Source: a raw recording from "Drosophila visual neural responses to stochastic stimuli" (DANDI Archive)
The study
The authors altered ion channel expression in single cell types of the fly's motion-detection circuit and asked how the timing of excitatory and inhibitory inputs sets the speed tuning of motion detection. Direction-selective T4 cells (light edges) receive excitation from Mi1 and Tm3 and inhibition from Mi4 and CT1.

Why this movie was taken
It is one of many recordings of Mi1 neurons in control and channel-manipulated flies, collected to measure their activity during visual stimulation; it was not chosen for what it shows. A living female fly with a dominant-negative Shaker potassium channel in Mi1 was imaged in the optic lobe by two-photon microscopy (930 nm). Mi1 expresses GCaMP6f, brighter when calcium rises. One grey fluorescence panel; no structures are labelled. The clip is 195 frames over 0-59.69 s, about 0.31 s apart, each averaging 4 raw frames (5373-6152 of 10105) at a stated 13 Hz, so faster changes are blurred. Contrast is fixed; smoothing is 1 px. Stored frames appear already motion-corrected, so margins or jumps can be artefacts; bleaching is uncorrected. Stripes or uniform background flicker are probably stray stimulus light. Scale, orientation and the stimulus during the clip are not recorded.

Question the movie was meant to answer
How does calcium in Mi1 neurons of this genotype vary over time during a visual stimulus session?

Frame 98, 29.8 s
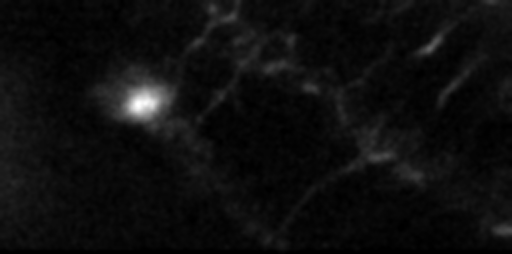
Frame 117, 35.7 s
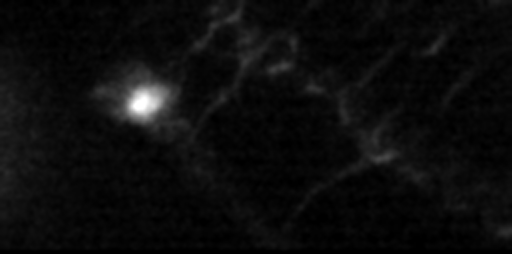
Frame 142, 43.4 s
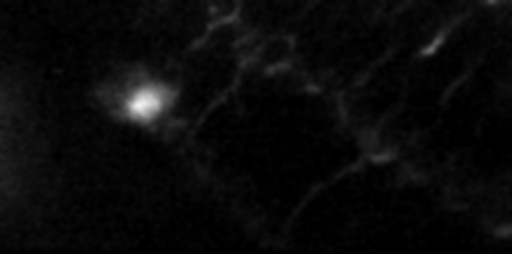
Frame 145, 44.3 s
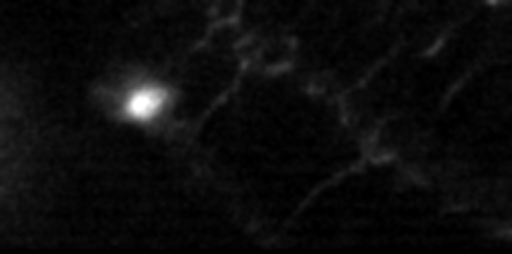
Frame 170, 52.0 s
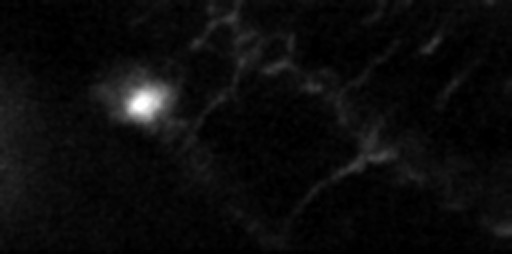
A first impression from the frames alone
One Mi1 process is strongest several seconds after its neighbours in three successive cycles. The notes record that the outlying pair steps up near 29.2, 39.1 and 49.2 s, while the curved neurite is strongest near 33.5-34.8, 42.5 and 52.0-53.5 s. The contact sheets agree: the curved neurite and its branch are conspicuous at 33.8, 42.5, 52.0 and 52.6 s and faint at 28.9 and 57.8 s. A lag of about three to five seconds is much longer than an Mi1 response to the same light step, which in other work begins in a fraction of a second. The columns therefore probably receive different drive: a pattern reaching them in turn, a later event within each epoch, or a response at stimulus offset. A slow depth shift locked to the cycle is the main alternative. The varying lag fits a stochastic pattern better than a fixed cellular delay.

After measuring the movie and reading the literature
Late-rising fly neurite probably follows its own input
One fly visual neuron was most active late in three successive five-second display periods, but in one of the three a neighbour peaked even later, so it most likely received different visual input rather than having a fixed delay of its own.

Mi1 neurons relay light increments, one per column, so each should follow the light at its own point in space. The first reader saw one curved Mi1 process peaking three to five seconds after two neighbours in three cycles.

The tests that would settle the cause, alignment to the stimulus and receptive-field mapping, cannot be run: the stimulus is not stored. A peak lag of that size holds in only one of three cycles against neighbour A and two of three against B; in the middle cycle A peaks later.

What remains is real. The neurite and branch, and less fully the bouton, brighten together in three of three bouts. The proximal neurite keeps its width while its brightness doubles, and brightness hardly follows image shifts. It stays visible when dim. Motion is a poor account, though not excluded without a red channel. Averaging four frames blurs 0.3 s, too little to make the delay.

Faint scan stripes switch between two states every ten seconds in six of six movies, giving an internal clock. Against A, the process is weighted later by 1.3, 0.4 and 0.8 s in three of three cycles; against B this is clear in two. In the first of these cycles it begins rising within about 0.7 s of the switch and has a larger second hump. The process also barely responds in the first three epochs, while A responds in all six.

The best explanation, about 65% likely and untested, is that columns saw different parts of a varying pattern. The changing lag fits this better than a fixed delay. Several measurements go against it or weaken it. The half-rise is late in all three cycles. About a third of the excess in two cycles comes after the switch back, so an end-of-epoch response or slow decay is possible. Which stripe state is the patterned stimulus is uncertain: in two of five other movies more points follow the other state, and two main-movie processes rise in it at about 16.5 s.

Timing spread over 1.5 s within an epoch occurs in four of five other movies, including control and eag, so nothing ties it to the Shaker manipulation. No other movie showed a persistent lag, but that test would have missed this process too.

The source paper could not be opened; the record does not mention this. The nearest work I opened maps Mi1 receptive fields with independently flickering bars (PMC13211874), under which columns would be expected to differ. A receptive-field shift by retinal movement (PMC10103069) is possible but untested. I take this as an ordinary case.

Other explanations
1. Response to the end of the epoch, or slow decay past it: about 12%. For: the 34.5 s peak is at the transition, and about a third of the excess in 2 of 3 cycles follows it. Against: peaks at 41.5 and 52.9 s fall 2.2-3.6 s into the epoch, and the rise begins before the transition in 3 of 3.
2. Slow cycle-locked movement: about 5%. Against: proximal profile sd 3.5-3.6 px both quiet and bright while amplitude doubles (50 to 101-114); correlation with shifts 0.17-0.23, with static-region similarity 0.05. For: the profile centre wanders by up to 1 px, and the distal part by about 1.5 px. No red channel.
3. Slower or adapting physiology of this one cell, e.g. uneven ShDN expression: about 8%. Same-direction half-rise lag in 3 of 3 is for it; the variable lag and early rise at 29.8 s are against.
4. Receptive-field or single-cell gain shift near 29 s (retinal movement, state): about 10%. For: quiet in the first 3 epochs, responsive in the last 3. Against: quiet-then-responsive points by a loose threshold also occur in the control (8 of 67), eag (4 of 45) and same-fly (5 of 47) movies. Eye position and state not recorded.

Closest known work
Nearest: PMC13211874 (opened, passages): Mi1 GCaMP6f responses to ternary noise bars of 5 deg, each changing independently at 20 Hz, and Mi1 receptive fields with a fast ON and slow OFF part. Same: local drive of Mi1 under spatially varying noise. Differs: averaged filters, control and C2 silencing; no second-scale lag between neighbours. Left as new: one process's late weighting in three cycles, which has no tested cause.
PMC6823504 (opened, passages): Mi1 ArcLight and iGluSnFR imaged at about 13 Hz with stochastic light. The voltage stimulus was full-field, which predicts synchronous cells, so it does not explain the lag.
PMC10103069 (opened, passages): retinal movements shift receptive fields; mechanism for rival 4, not measured in Mi1.
PMC9651947 (opened, passages): trial-to-trial gain changes and failures in visual projection neurons, shared across glomeruli, unlike here.
PMC10882054 (opened, passages): functional variability among Tm9 cells; a different type.

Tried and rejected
Repeated frames: none. Background light: the process correlates -0.04 to 0.11 with local background. Fixed lag by cross-correlation from A or B: r only 0.49-0.55, at 1.8-2.8 s, with one spurious lag of -7.7 s. Shared clock by raw frame number: onset phase differs between files.
Processing: averaging 4 frames blurs by 0.31 s and cannot create lags of 0.8 s or more, and 2-frame re-binning keeps the process's peaks late (2.2-5.5 s) but makes A's unstable. One focal plane only: an out-of-plane cell could add to the bouton. The 60 s excerpt gives three cycles, too few to tell a repeating lag from chance, and could itself create the apparent switch at 29 s. Automatic ROIs merge neighbours.

